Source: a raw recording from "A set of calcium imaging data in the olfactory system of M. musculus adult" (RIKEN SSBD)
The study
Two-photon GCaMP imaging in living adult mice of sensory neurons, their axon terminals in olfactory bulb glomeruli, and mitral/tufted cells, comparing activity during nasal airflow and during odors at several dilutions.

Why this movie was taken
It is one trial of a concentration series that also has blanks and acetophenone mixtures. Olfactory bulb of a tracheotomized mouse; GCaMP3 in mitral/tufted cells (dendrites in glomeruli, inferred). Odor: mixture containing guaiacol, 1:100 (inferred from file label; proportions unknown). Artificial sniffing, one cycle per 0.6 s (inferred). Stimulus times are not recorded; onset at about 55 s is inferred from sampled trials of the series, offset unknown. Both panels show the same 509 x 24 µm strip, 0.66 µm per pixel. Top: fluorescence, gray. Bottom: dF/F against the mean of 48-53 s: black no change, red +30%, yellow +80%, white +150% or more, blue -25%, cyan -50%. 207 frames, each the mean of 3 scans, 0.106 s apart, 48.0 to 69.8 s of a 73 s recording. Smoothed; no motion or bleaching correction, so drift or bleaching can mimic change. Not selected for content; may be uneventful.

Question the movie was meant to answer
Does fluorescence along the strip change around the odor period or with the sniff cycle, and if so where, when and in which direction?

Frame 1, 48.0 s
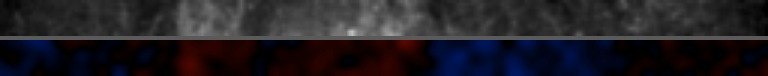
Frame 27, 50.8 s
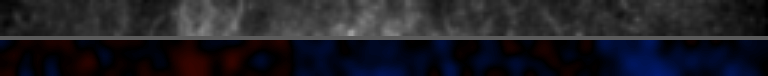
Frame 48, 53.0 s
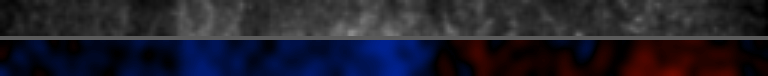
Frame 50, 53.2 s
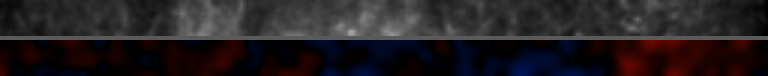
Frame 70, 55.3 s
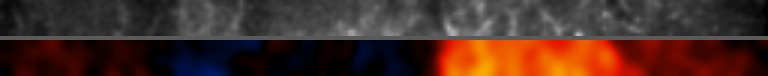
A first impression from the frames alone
Odor shifts the sniff phase of the wider tuft, and the new phase outlasts the odor. Frames, with notes: the two tufts peak together before odor. During odor the narrower tuft peaks about 0.2 s after the wider one. After odor input has drained (62.5-65 s) the wider tuft still rises with the far stretch, which it nearly opposed before odor. Established: odor can change mitral/tufted response phase relative to the sniff. Inference: persistence for several seconds without odor elevation points to a changed state of input or inhibition, a short trace of recent odor, rather than simple addition of an odor burst. The post-odor swing is only about 4%, so the phase estimate is weak.

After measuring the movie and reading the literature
A glomerulus keeps odor timing after strong odor
In the single trial with the most concentrated odor, one smell-processing spot in a mouse's brain kept pulsing near its odor-driven point of the artificial sniff for about five seconds afterwards, whereas after three weaker odors it nearly fell silent and then returned to its usual timing; leftover odor drive is the likeliest but untested cause.

The cause is untested. Only one 1:100 trial could be opened, odor at the nose was not recorded, and sensory input was not imaged.

What is seen: glomeruli here follow the artificial sniff in clean air. The wide and narrow tufts rise together and nearly oppose the far stretch. In 23 of 23 odor-free windows the wide tuft lags it by 124-171 degrees. During odor the wide tuft moves ahead of that clock in 4 of 4 odor trials, not in the blank, and at 1:100 the narrow tuft follows it by about 0.2 s.

After the 1:100 odor, 4 of 4 windows from 62.1 to 69.3 s give -22, -8, +3 and +19 degrees, far outside the odor-free range. The swing is 13-18% peak to peak until about 66 s, not 4%, then shrinks to about a quarter of its pre-odor size. After 3 of 3 weaker odors the tuft instead nearly stops pulsing and returns near its old phase. The silent square lies between the tuft and the far stretch, which argues against bleed-through. Three-scan averaging is the same throughout, the dF/F display was not used, and motion was small.

The reader's premise that odor elevation had ended is doubtful. The weaker odors leave this tuft 15-21% below baseline; after 1:100 it stays at baseline until about 66 s, then falls to -15% as its rhythm fades. Leftover odor drive, or prolonged receptor activity gated by inhalation, fits this best, at about 55%.

Several measurements oppose it. The wide tuft is later with dilution, but the narrow tuft is not and the left glomerulus goes the other way. Within the 1:100 odor period the wide tuft does not get later as its signal falls threefold. The sensitive left glomerulus shows no leftover response. Simple addition of rhythms fits only if a weak-odor phase is assumed. The narrow tuft also recovers at a shifted lag after acetophenone, so displaced timing may be a general recovery feature. A lasting change of inhibition, about 25%, remains open.

The probable source, Iwata 2017, was not readable; its title suggests that in-odor phase is its own subject. The nearest opened papers describe seconds-long mitral/tufted afterimages (PMC13066794) and graded phase advance with excitation (PMC7378796). I found no report of displaced sniff phase after odor, in a limited search. What may be new is one glomerulus in one trial. Useful next: repeated 1:100 trials, sensory-axon imaging, an odor sensor at the nose, and longer recordings.

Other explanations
(1) Changed inhibitory or intrinsic bulb state (persistent discharge, afterimage) re-timing unchanged air-driven input: about 25%. For: L shows no leftover odor, SQ stays suppressed, dilution rule fails outside W. Against: higher mean that collapses with the rhythm; 3 of 3 weaker odors leave suppression without re-timing. Input was not imaged.
(2) Sum of the air rhythm (+150) and the in-odor rhythm at its own 1:100 phase (-45): disfavoured; non-negative fit leaves 0.025-0.064 of a 0.03-0.09 swing. With the 1:8100 phase residuals are <=0.013, and with the 1:900 phase zero but with implausibly large cancelling components (0.2-0.45 each). The test depends on the assumed phase, so it neither proves nor excludes addition of weak odor (which is a form of the best explanation).
(3) Ordinary trial-to-trial or slow-drift difference unrelated to concentration: about 10%; one 1:100 trial cannot exclude it. Blank and 23 odor-free windows show no such excursion.
(4) Bleed-through from F or general neuropil: about 5%. For: the late phase is close to F's. Against: silent SQ lies between (0.004); W nearly flat beside swinging F in 1:900.
(5) Motion, focus or baseline slope: about 5%. Against; phase persists when the mean is flat.

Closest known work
Nearest opened for the after-effect: PMC13066794: mouse mitral/tufted glomerular responses persist for seconds after odor, anticorrelated with the odor response. Same: seconds-long post-odor trace in the same compartment. Differs: amplitude patterns; no sniff phase in the passages read. 
Nearest opened for the phase: PMC7378796: putative mitral cells fire earlier in the sniff in a graded way with stronger excitation. Same: odor advances phase. Differs: spikes; no post-odor phase in the passages read.
PMC4672005 (opened): dilution and adaptation both delay mitral/tufted responses. Same as W; here N and L do not follow it.
PMC8059884 (opened): some glutamate signals onto mitral/tufted dendrites return slowly after offset. Same: outlasting drive; phase after odor not seen in the passages read.
Iwata 2017 (not open). Matsumoto 2009 'Odor-induced persistent discharge of mitral cells' and Patterson 2013 'persist as an odor afterimage' (titles only; PMC3761593 not open).
Left as possibly new: sniff phase staying displaced after odor in one glomerulus, in one trial at 1:100.

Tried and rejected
Pump drift and F's own response: period equal in all trials, F back on its clock. Frequency choice: W-F lag unchanged for 1.66-1.68 Hz. Bright single process: all W parts agree. Bleed-through: a check. A general dilution-latency rule: rejected, W only; my first version leaned on it too much. Also against tidy recovery: SQ after 1:8100 falls again to -0.26 by 69 s with a shifted lag (-89), and SQ after acetophenone 1:900 is weak at 62.4-65 s (0.038) and shifted late (-104). N after acetophenone 1:900 is nearly silent, then returns at +75 to +88, not its pre-odor +126 to +139, so shifted lags during recovery are not unique to W. First script failed on syntax, rerun. Second 1:100 movie refused. Search allowance exhausted, so absence in print is weak.

